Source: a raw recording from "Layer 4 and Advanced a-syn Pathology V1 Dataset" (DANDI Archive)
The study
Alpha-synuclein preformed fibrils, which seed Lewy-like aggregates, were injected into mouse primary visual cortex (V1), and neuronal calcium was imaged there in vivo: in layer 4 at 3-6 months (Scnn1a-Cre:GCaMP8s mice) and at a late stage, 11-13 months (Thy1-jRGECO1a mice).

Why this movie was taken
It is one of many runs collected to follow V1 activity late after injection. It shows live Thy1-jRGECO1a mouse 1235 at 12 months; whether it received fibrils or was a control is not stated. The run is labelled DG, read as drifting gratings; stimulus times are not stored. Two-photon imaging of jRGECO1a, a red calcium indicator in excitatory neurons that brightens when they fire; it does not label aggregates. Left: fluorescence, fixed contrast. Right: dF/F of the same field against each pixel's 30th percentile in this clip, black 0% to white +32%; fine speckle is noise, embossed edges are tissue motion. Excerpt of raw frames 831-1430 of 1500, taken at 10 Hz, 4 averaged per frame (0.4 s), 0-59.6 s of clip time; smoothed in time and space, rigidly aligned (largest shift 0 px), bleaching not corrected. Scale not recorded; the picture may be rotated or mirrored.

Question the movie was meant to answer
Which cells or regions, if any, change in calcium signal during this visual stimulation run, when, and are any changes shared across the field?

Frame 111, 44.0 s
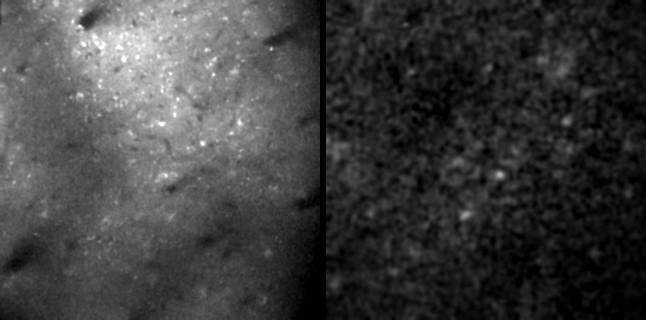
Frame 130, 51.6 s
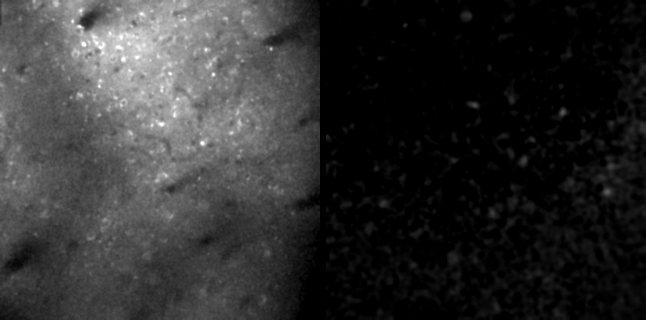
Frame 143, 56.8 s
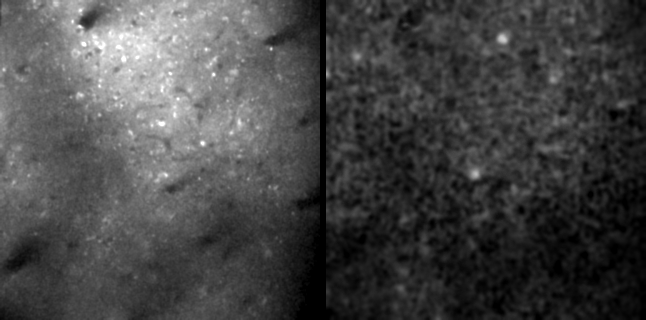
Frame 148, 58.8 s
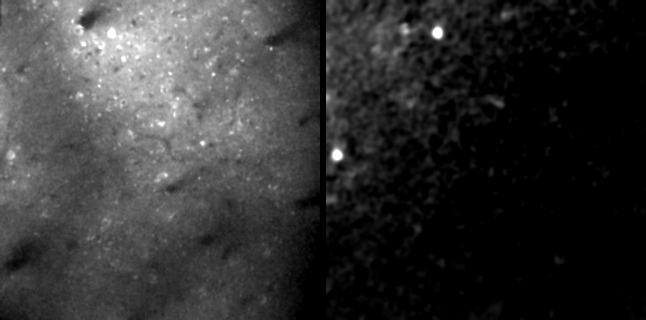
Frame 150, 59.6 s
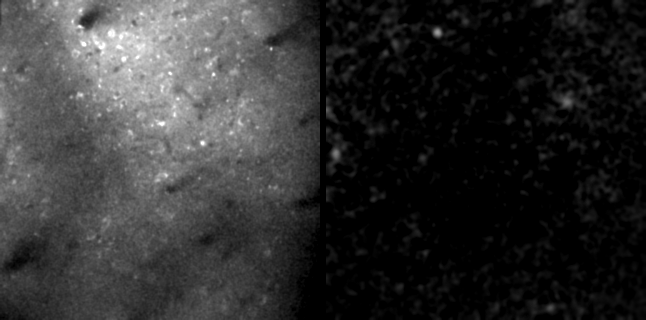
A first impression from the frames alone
Two distant neurons repeatedly share episodes, ending in the largest transients of the clip as the rest of the field falls silent. Seen: both cells saturate the dF/F scale at 58.0-58.8 s, brighten visibly in the raw fluorescence and decay together by 59.6 s. The same two positions were active together near 37.2 s and, per the notes, weakly near 46.8 and 55 s. The shared signal was climbing at 37.2 s but collapsing at 58.8 s, so their pairing does not simply follow neuropil drive. Known: mouse V1 tuning is largely intermixed, so distant cells can share tuning, and like-tuned excitatory cells connect preferentially. Inference: a two-cell sub-ensemble with common drive. Against a strict pair: the edge neuron also fired alone at 32-34 s. The cause of the much larger final amplitude is unknown; a preferred grating, an arousal event or abnormal bursting are all possible.

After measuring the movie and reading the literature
Two distant visual-cortex neurons sometimes fire together
Two nerve cells half a picture-width apart in a mouse's visual cortex lit up together in four of their five or six active moments in one minute, most strongly at the end; this is what ordinary shared cortical activity, and partly chance, can produce, and the tissue around both cells was active at the end rather than silent.

Tests that came out against the finding, or could not be run, come first. Gratings cannot be aligned, and only a 60 s excerpt of smoothed, clipped frames is available. In the half of the clip when both cells are active, their event matches do not clearly beat chance: three against 1.4 expected, p = 0.08. Before the final event, 12-15 of 741-2,315 similarly active, distant pairs correlate at least as strongly after motion is regressed out, and one of 500 overlapping patches around the edge cell matches the other cell as well as the edge cell does.

What is seen is nonetheless real activity. One cell lies in the bright upper tissue, the other at the left edge. At 58-59 s both brighten with a cell-body shape. The edge cell rises 56%, the largest peak of 485 regions; the upper cell's size is unknown because its pixels are clipped. Four of five upper-cell events and four of six edge-cell events coincide, near 37, 47, 55 and 58 s. The 37 s event in the upper cell is small and not clearly cell-shaped. Each cell also fires without the other. Over the whole clip this coincidence beats random placement (p = 0.005; 0.008 without the final event) and circular shifts. Part of that advantage comes simply from both cells being quiet for the first 30 s.

The contrast with a silencing field is wrong on the cells' own side. The fall is on the lower right; the upper left, around both cells, is raised, and the difference between the sides reaches its maximum for the clip at 58.4 s. Two other upper-left regions peak then. The final event is a regional rise in which these two cells respond strongly. Tissue displacement was near its largest at 55 and 58 s; that the animal moved is inference.

Coactive, spread-out V1 pyramidal cells are established (PMC8376248), as are correlations that barely fall with distance (PMC13012721). Distant pairs above r 0.58 remain after motion regression in four of five other movies, and above 0.70 in three. Whether this pair recurs could not be tested. Fibril seeding can raise synchrony in another area (PMC8643497), but this mouse's treatment is unstated, so nothing here bears on disease. Cause and mechanism are untested; the claim covers two cells, four shared events and one minute. Averaging and smoothing blur timing by under a second and favour overlap, but cannot invent the two cell-shaped events.

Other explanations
1. Chance overlap of two cells that both become active after 30 s, about 0.22. For: p = 0.05-0.12 in that window for event matching. Against: p = 0.019 for motion-regressed correlation in 30-57 s; lag peak at zero.
2. Arousal or body movement as the main cause, about 0.15. For: field displacement is near its maximum at 55 and 58.4 s (0.3-0.46 px). Against: unremarkable at 37 s and about 0.15 px at 46.8 s; few cells join. No pupil or running record.
3. Motion or focus artefact, about 0.05. For: A lies near a vessel, motion plus trend explain 57% of its variance and 24% of B's before the last event. Sharpness around B rises to z 3.9 at 58.4 s, but with B masked it stays within -1.0 to 0.8 until frame 149, rising to 3.9 only in the last frame, perhaps an end effect of the smoothing. Against: soma-shaped difference images, and the signal outlasts control patches.
4. Abnormal bursting from synuclein pathology, about 0.03: no treatment label, no aggregate label, nothing tests it.
5. Neuropil contamination: local rings correlate at 0.90 between the two sites, but ring subtraction leaves the events.

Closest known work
Nearest: PMC8376248 (opened at passages): ensembles of coactive layer 2/3 neurons in awake mouse visual cortex, spontaneous and evoked, identified with circular-shift surrogates. Same: small coactive sets of V1 pyramidal cells, same kind of test. Differs: minutes of recording repeated over weeks, and no disease model. Left as new: nothing beyond one more, weaker example.
PMC13012721 (opened at passages): noise correlations in V1 fall only about 0.02 per mm and depend most on tuning similarity, so distant correlated pairs are expected. Differs: thousands of cells, known stimuli.
PMC5519560 (opened at passages): neuropil during gratings is coherent to at least 200 um, with lower, flatter cell-pair correlations. Differs: other indicators, known stimuli.
PMC8643497 (opened at passages): striatal fibril seeding raises pairwise correlation during whisking in S1 layer 2/3 at nine months. Differs: S1, group averages with controls; no group label here.
PMC6181368 (opening only): Thy1-jRGECO1a mouse lines.

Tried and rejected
Splice or duplicated frames: frame differences normal. Motion as whole cause: shifts, vessel, sharpness and control masks. Regional neuropil as whole cause: partial correlation stays. Finding the cells in the mouse's other runs: registration failed. 'Unique pair': rejected, other ROIs join and activity-matched pairs do as well. My first statement that the B-region sharpness is flat was too strong and is replaced. Could not be run: grating alignment, all 1500 raw frames, unclipped values, deconvolution, structural channel. Processing: four-frame averaging and 1-2-1 smoothing blur timing by about 0.4-0.8 s and widen events, so they help brief overlaps and raise correlations, but cannot create two soma-shaped events. Clipping hides A's size. The 60 s excerpt ends during the last decay and cannot show what follows.

